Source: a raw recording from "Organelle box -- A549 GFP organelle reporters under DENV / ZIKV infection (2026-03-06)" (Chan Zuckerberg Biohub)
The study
Live A549 human lung adenocarcinoma cells, each well carrying one GFP-tagged organelle marker (MAP4, TOMM70, VPS35, ATG101, ATP1B3 or PEX3), were imaged in 3D every 6 h on a spinning-disk confocal under four conditions: two uninfected wells, one Dengue-infected and one Zika-infected. The collection lets organelles and cell shape be compared with and without virus.

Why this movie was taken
It is one uninfected control field (well A6) of the PEX3 set, which has 17 control, 9 Dengue and 8 Zika fields. It was not chosen for what it shows and may be uneventful. Left, grey: GFP-PEX3, marking peroxisomes, as a maximum projection that may not span the full cell depth (gamma 0.7; brightest parts can saturate). Right, grey: label-free phase, one plane, reconstructed from brightfield. Scale 0.353 µm per pixel. Only 4 frames, at 0, 6, 12 and 18 h after the first frame, so cells can move, divide or detach unseen between frames. Contrast is fixed; bleaching, drift and focus are not corrected. Fields of one well may overlap and are not independent replicates.

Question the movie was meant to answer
Without virus, do the amount, brightness and distribution of the peroxisome signal, and the number, shape and arrangement of the cells, change over 18 h, and if so how?

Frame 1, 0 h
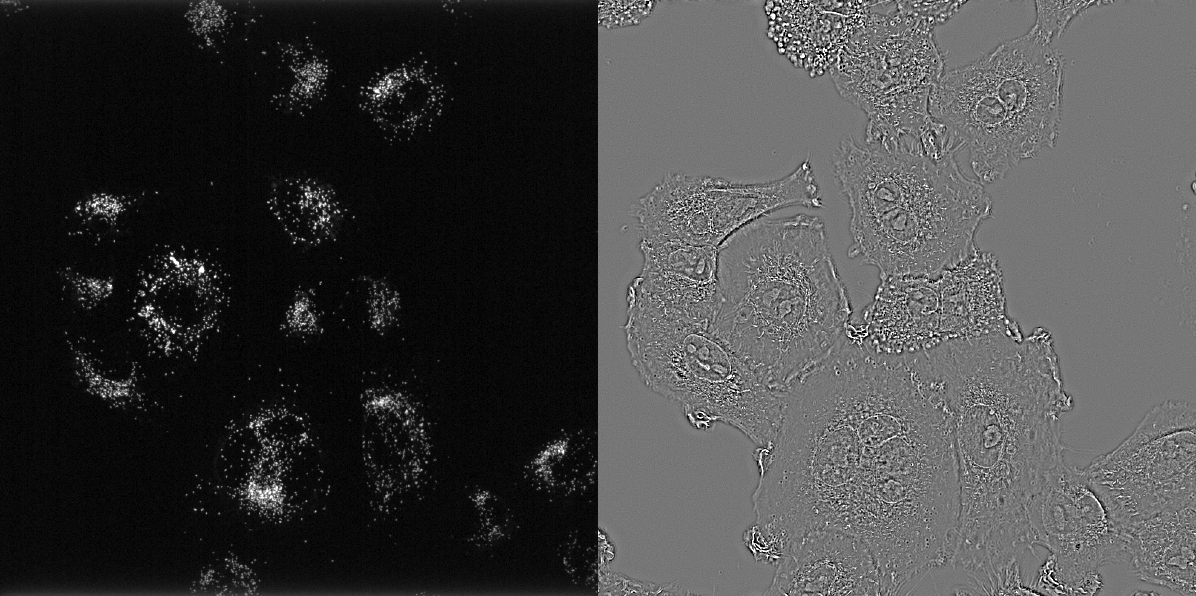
These A549 lung epithelial cells carry GFP on PEX3, a peroxisomal membrane protein that docks PEX19 with its cargo of new membrane proteins. The marker therefore reports peroxisomes, which oxidise very-long-chain fatty acids, make ether-lipid precursors and break down peroxide. In mammalian cells they use microtubules for occasional motor-driven runs, but mostly jiggle (PMC6284566), and their number balances growth and fission against pexophagy. They also host MAVS antiviral signalling. In other work flavivirus capsid bound PEX19 and peroxisomes were lost, though the loss did not require that binding (PMC8874546). This uninfected field tests how much the population drifts without virus.

At the start about 17 cells with signal form a loose, spread epithelial patch with broad contacts and roughly a third of the field bare, so they have room to move and divide. Their peroxisomes are discrete puncta, which suggests that PEX3 is reaching its membrane. Most gather near the nucleus, probably around the microtubule-organising centre: as a ring with several brighter clumps in one flat cell, a one-sided crescent in its neighbour. A very large cell appears to hold several nuclei, with peroxisomes packed densely beside and between them, perhaps after failed cytokinesis or fusion. Signal differs between cells, through expression, peroxisome number or thickness. A few compact cells are granular, with round beads along their free margins, which are more like surface blebs than lipid droplets. Two of them lie nucleus to nucleus with peroxisomes at their far ends, so they may be recent daughters still respreading. No cell is clearly in mitosis.

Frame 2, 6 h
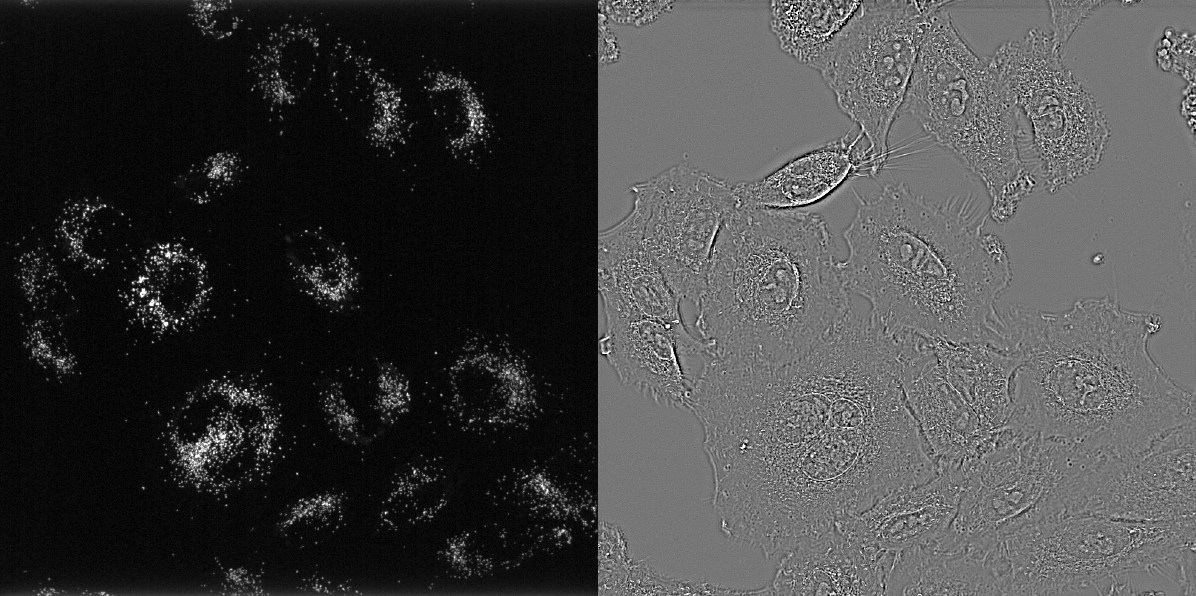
The cells are remodelling the patch, moving and spreading while keeping a dense, mostly perinuclear peroxisome population; bare substrate falls from about 35% to 24% of the field. The cell below the upper group has lost its contact with it and trails fine strands, probably retraction fibres. Nearby, a narrow, thick cell has either retracted or recently divided; its peroxisomes cluster toward the end bearing long fibres. The two compact granular cells probably became the flatter, smoother pair beside the giant cell, whose peroxisomes again lie on opposite outer sides. That fits respreading, perhaps of daughter cells, rather than terminal stress, while other beaded cells remain or enter at the field's edges.

The giant multinucleate cell's summed peroxisome signal is about half as high again, with more puncta around its nuclei alongside the original dense cluster. Net growth, spreading of stacked peroxisomes, or more of the cell falling within the projection could explain this. Its ring-shaped neighbour keeps its ring and an almost unchanged total, but the bright clumps already present at 0 h now lie mainly on one side. Roughly three or four more cells carry signal in the field, but the 6 h gap cannot separate division from immigration. Without virus, then, layout drifts considerably, with no sign of general peroxisome loss.

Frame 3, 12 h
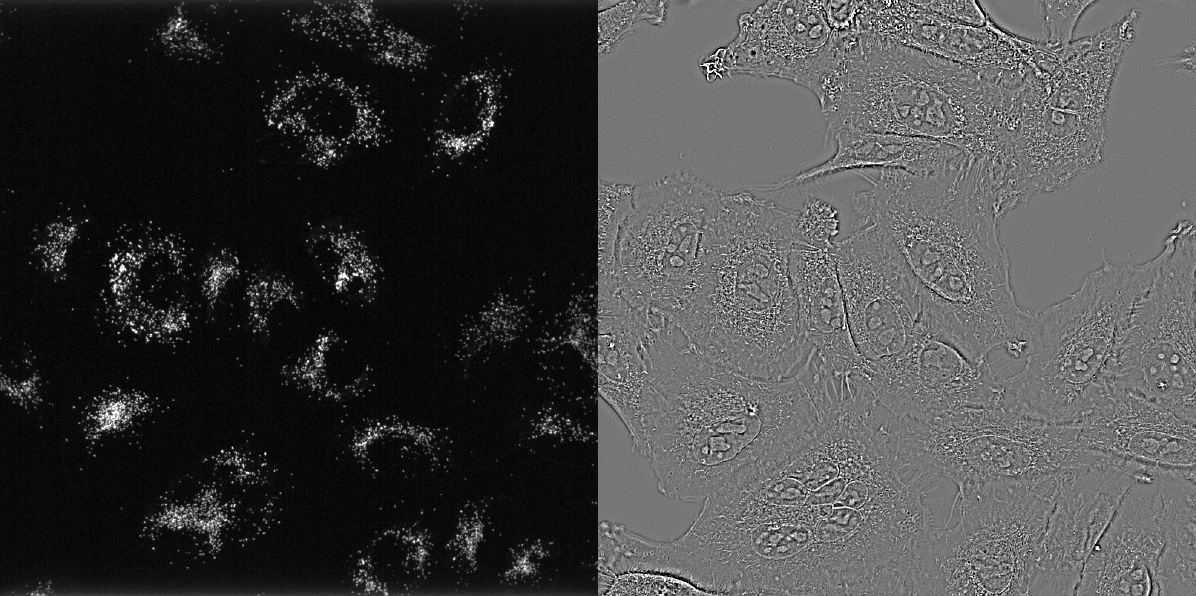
The cells are closing up the patch: the central cells have regained the contact with the upper group that was lost at 6 h, and narrow cells have wedged in beside the ring cell. Only about 15% of the field is still bare. Two of the narrow cells may be the pair that lay beside the giant cell, but the 6 h gap makes that uncertain. The thick, fibre-trailing cell has probably flattened beneath the upper group. Roughly similar numbers of cells carry signal, and none is clearly in mitosis.

Several nuclei are now distinct in the giant cell, which has moved roughly 30 µm away from the ring cell. Its peroxisomes have thinned around the nuclei while the dense cluster between them persists. Its summed signal is back near the starting level, so the 6 h gain was temporary and more likely reflected spreading of stacked peroxisomes or a change in projected depth than lasting growth. The ring cell keeps its ring and one-sided clumps, so that arrangement can be stable for hours; one neighbour has gained a bright clump, perhaps clustered peroxisomes. Peroxisomes elsewhere remain punctate and mostly perinuclear, without general loss.

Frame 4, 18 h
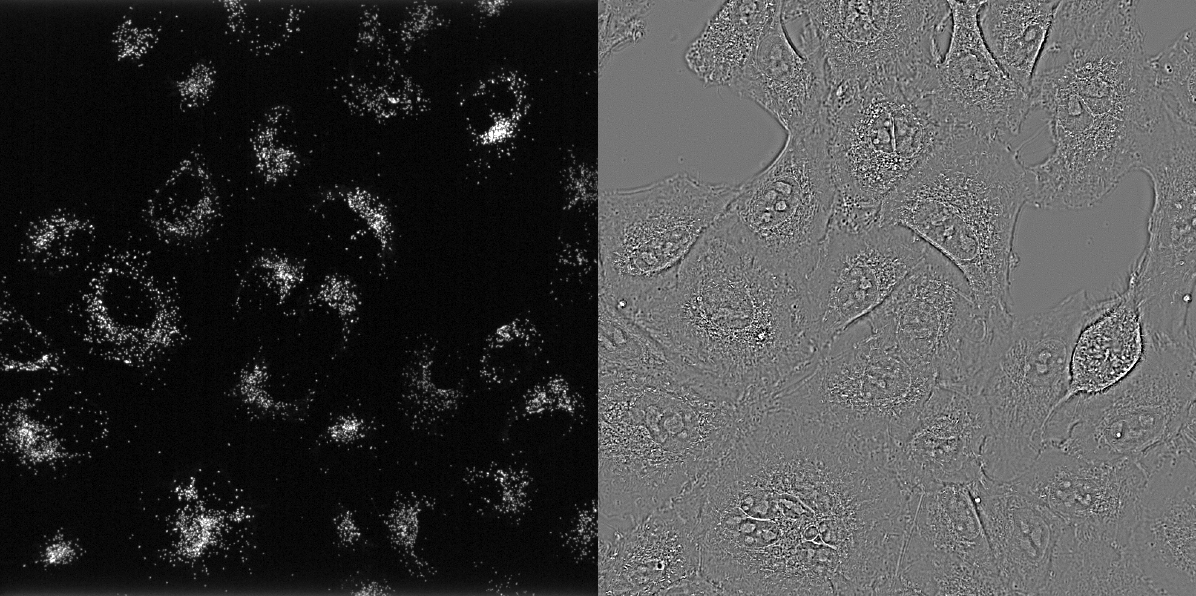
The cells have nearly closed the patch, leaving about 8% of the field bare, and about 30 now carry PEX3 signal, up from about 22. Some are small and closely spaced, which fits recent division, but immigration is equally possible. One granular cell beside the remaining gap has drawn up into a thick spindle. No nuclear outline is clear in it and its punctate peroxisomes surround an empty centre, so it may be entering mitosis, though no chromosome plate is visible and simple retraction would look similar.

The large ring cell keeps its ring, but the bright clumps it carried through 12 h have largely dispersed. Its summed signal stayed within about 7% of the starting value in every frame, so the clumps probably spread out rather than being degraded. In contrast, a cell in the upper group now gathers peroxisomes into a much brighter juxtanuclear clump, probably through microtubule transport. The giant cell's peroxisomes lie densely between its nuclei, perhaps around shared or clustered centrosomes.

Over 18 h without virus, crowding and shape changed greatly and arrangement varied by cell, while peroxisomes stayed punctate and mostly perinuclear. The total signal rose by about two thirds, roughly in step with cell number, with no obvious general loss per cell.

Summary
Peroxisomes import membrane proteins through PEX3 and, in mammalian cells, can be moved along microtubules, so their arrangement can shift while the population persists. At 0 h, spread A549 cells formed a loose patch with about a third of the field bare. Their peroxisomes were discrete puncta around or beside nuclei, and a few compact cells were granular and beaded. By 6 h the cells had moved and spread, a granular pair had probably flattened, and one narrow cell trailed probable retraction fibres. By 12 h a contact lost at 6 h had been regained. By 18 h only about 8% was bare, and about 30 cells carried signal, up from about 17 at 0 h; division, immigration or both could explain this.

Peroxisomes stayed punctate and mostly perinuclear, though individual cells rearranged them. The large ring cell kept its ring and nearly constant total signal, while its bright clumps, present from 0 to 12 h, had largely dispersed by 18 h. The giant multinucleate cell's signal rose by about half at 6 h and was back near its starting level by 12 h, while peroxisomes persisted between its nuclei.

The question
Largely answered for this field. Cell number and coverage clearly and progressively increased (bare area about 35, 24, 15 and 8%), and the cells became more crowded and varied in shape. Total peroxisome signal rose about 69% and the number of detected puncta about 59%, roughly matching the rise in cells, so signal per cell changed little. Median punctum brightness stayed level, giving no sign of strong bleaching or general loss. Three other uninfected fields also gained total signal, by about 43 to 88%, so a rise with crowding is normal here. Distribution stayed mostly perinuclear, with rings, crescents and clumps changing cell by cell. Cell counts were made by eye, and thickness, projection depth, focus and saturation could hide modest changes. The 6 h gaps cannot separate division from migration, though other uninfected fields do contain dividing cells. For virus comparisons, signal should be normalised per cell and matched for crowding.

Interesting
1. The giant cell's peroxisomes gather between its nuclei in every frame. Its nuclei may share clustered centrosomes that focus microtubules. The arrangement is fairly certain, its cause is not. Test: label centrosomes and microtubules, then depolymerise microtubules with nocodazole.

2. Bright clumps disperse and form within hours: the ring cell's clumps dispersed between 12 and 18 h with little change in its total, while in an upper-group cell the one-sided signal at 12 h probably became the much brighter juxtanuclear clump at 18 h. The steady total argues against large-scale pexophagy in the ring cell; transport or tethering is likelier. In other work, excess PEX3 caused ubiquitinated, clustered peroxisomes and pexophagy (PMC8147788), so the tag could contribute. Confidence is moderate for clumping, low for mechanism. Test: minute-scale imaging with lysosome and LC3 markers, an independent peroxisome marker and PEX3 levels.

3. The compact granular pair beside the giant cell at 0 h is replaced by a smoother, flatter pair by 6 h. Their beads lie along the free margin like blebs, and their peroxisomes lie at opposite ends, so they may be daughters respreading after division; recovery from stress or loss of lipid droplets is also possible. Identity is uncertain, so confidence is low. Test: track cells every few minutes with membrane, DNA and lipid-droplet dyes.

